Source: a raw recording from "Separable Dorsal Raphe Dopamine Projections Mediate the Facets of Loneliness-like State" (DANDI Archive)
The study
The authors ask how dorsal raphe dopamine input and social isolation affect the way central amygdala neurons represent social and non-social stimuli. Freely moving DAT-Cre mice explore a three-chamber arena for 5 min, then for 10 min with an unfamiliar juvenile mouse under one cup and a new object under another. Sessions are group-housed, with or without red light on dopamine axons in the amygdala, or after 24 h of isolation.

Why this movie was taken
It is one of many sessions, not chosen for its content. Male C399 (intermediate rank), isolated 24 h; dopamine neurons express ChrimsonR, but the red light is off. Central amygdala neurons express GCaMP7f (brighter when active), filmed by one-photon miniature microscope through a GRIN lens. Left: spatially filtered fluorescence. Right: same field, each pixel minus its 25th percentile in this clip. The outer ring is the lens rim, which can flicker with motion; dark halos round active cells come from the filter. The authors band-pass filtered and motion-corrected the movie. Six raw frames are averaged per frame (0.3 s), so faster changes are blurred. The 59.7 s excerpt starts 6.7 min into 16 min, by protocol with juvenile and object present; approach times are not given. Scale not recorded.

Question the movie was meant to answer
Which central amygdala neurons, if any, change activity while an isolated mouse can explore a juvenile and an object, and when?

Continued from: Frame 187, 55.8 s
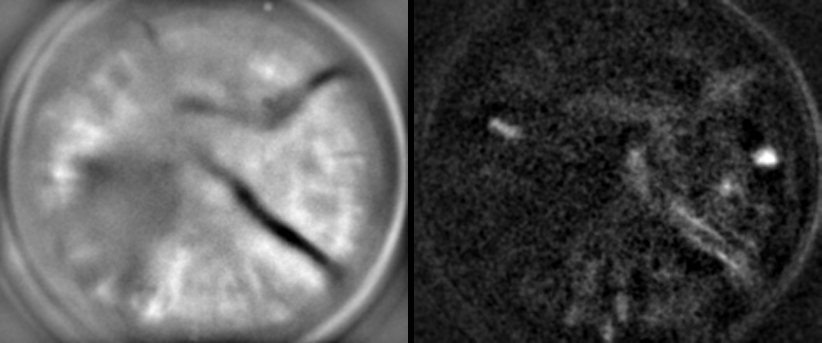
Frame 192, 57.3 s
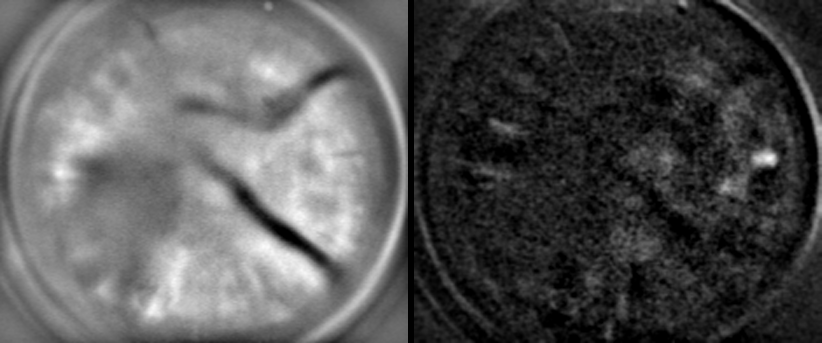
The marginal neuron keeps firing while its partner across the field winds down, so their paired onset has not become sustained joint activity. The marginal cell stays compact and intense throughout, dimming only modestly by 57.0 to 57.3 s. It has now been bright for over 3 s, which fits continued spiking better than one brief burst, although the last change in its shape coincides with a strong rim shift. The cell across the field fades in place to a thin remnant, as expected if calcium is being cleared. The streak below it at 57.3 s comes with the motion and is probably displacement.

Between the vessels, the long-active cell is weak but not silent. From 56.1 s a dim patch joins its marginal side and largely persists, perhaps a neighbour starting to fire weakly or out-of-focus signal.

The lower vessel's bright walls disappear by 57.0 s while the marginal cell remains, supporting an optical or blood-volume origin for them. The lower-margin streaks also weaken and remain unresolved.

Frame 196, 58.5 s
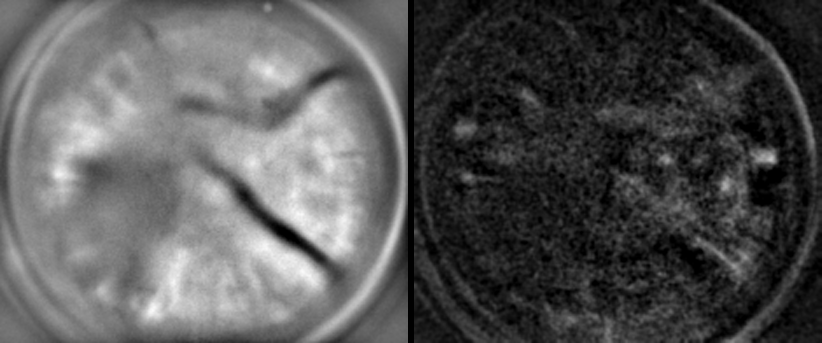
The marginal neuron keeps firing while activity around it stays weak and sparse. It holds its place and most of its signal to 58.2 s and dims modestly by 58.5 s, so spiking probably continues but may be slowing. The deepening dark zone beside it could be a filter halo or displacement, so it is not evidence of an inhibited neighbour.

Between the vessels, a small, more inward spot condenses by 57.6 s, is clearest at 57.9 s as the rim calms, and persists more weakly, so a neuron there probably fired briefly. The long-active cell remains faintly elevated. The dim patch beside it never forms a separate soma, which favours out-of-focus signal or neuropil over a newly firing neighbour.

Across the field, a compact spot marginal to the fading elongated cell emerges by 57.9 s and holds to 58.5 s, in the place of the marginal patch that came on near 12 s, so it is probably that cell firing again. The elongated cell brightens briefly at 58.2 s and is then lost; with the rim moving, that is not a clear second burst. The lower vessel's bright wall again fits displacement.

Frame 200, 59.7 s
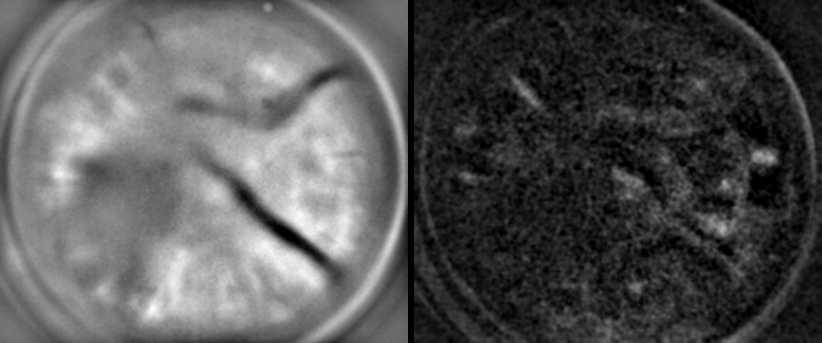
The marginal neuron remains the most persistently active cell as the excerpt ends. It keeps its place and stays bright through the calmer rim at 59.4 s, so it has been elevated for over 5 s, and continued spiking is likelier than leftover calcium from one burst. The long-active cell between the vessels also remains weakly elevated, while its inward neighbour falls to about half, consistent with calcium clearance.

Across the field, the compact spot that came on at 57.9 s dims after 58.8 s, so any burst there was short. Farther from the margin, an elongated source strengthens to 59.4 s despite the calm rim, probably an active cell or process; its thinner shape at 59.7 s may reflect motion. Two patches flanking the lower vessel appear only in the last frame, as the rim shifts, and cannot be confirmed, although one lies where a cell was active at 11 to 14 s.

Over the minute, neurons joined in sparse, partly overlapping bouts, and several fired more than once. Without approach times, none can be assigned to the juvenile, the object or movement, nor can isolation's effect be judged.

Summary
Central amygdala neurons, mostly GABAergic, inhibit one another and drive outputs that shape approach, avoidance and arousal. Spiking lets calcium in and brightens GCaMP7f. Over this minute a few neurons at a time rose above their own baseline, and most tissue stayed quiet. A cell near the lens margin fired in two bouts, from about 3 s and 7.5 s, overlapping a lower-margin cell at 12.6 s. Lower-margin neurons then dominated from about 20 to 30 s. From 33.6 s an intense neuron between the vessels took over; it weakened late but stayed detectable to 59.7 s, while neighbours joined around 40 and 44 s and ran down. Several cells fired repeatedly: the elongated neighbour at 25.5 and 44.4 s, a cell across the field at 23.7, 30.0 and 54.0 s, and one at the upper vessel's inner end at 20.7, 39.3 and 51.6 s. Another marginal neuron was strong from 54.0 s to the end. Rises longer than a few seconds probably reflect continued spiking. Rim and vessel edges that changed together were mostly brain motion or focus, not firing.

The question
The movie answers this partly. It shows which neurons changed and when: the marginal and lower-margin cells (12.6 s), the intense cell between the vessels (35.4 s, weaker at 51.9 and 59.7 s), its elongated neighbour (44.7 s), the cell across the field (54.0 s) and the late marginal neuron (59.7 s) are the clearest. Spots seen only during motion, such as those flanking the lower vessel at 59.7 s, do not count. It cannot say whether any cell responded to the juvenile, the object or movement, because approach times are absent. One isolated session cannot show isolation's effect, and a group-housed clip of the same mouse shows similarly sparse, staggered bouts. Baseline subtraction also hides constantly active cells and makes inhibited ones hard to detect.

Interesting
1. Bout length varies widely: the intense cell stays elevated for about 26 s, while others fall to half within 1–3 s, some in repeated bouts. This could reflect lasting drive, intrinsic excitability or distinct cell types. I am fairly confident of the difference, not its cause. Test with deconvolved traces across sessions, cell-type labels and slice recordings.

2. Strong activity moves from the lower margin (20–30 s) to between the vessels (33–50 s). Local groups may share input, or few cells may give this pattern by chance: among the cells measured, starts bunch in time no more than random ones would (at most five within 1.2 s). Confidence is low. Test whether nearby cells correlate more than shuffled traces after removing shared background and motion.

3. Neighbours often overlap, and the newcomer's loss by 33.6 s brings no rebound in its older neighbour. In slices, about 29% of lateral central amygdala pairs are connected by inhibition, and one neuron can halt another's firing (PMC5364643), so overlap suggests these neighbours are unconnected or that common excitation or disinhibition outweighs it. Confidence is low, since inhibition below baseline is poorly visible. Test by silencing single neurons holographically or with paired recordings in slices.

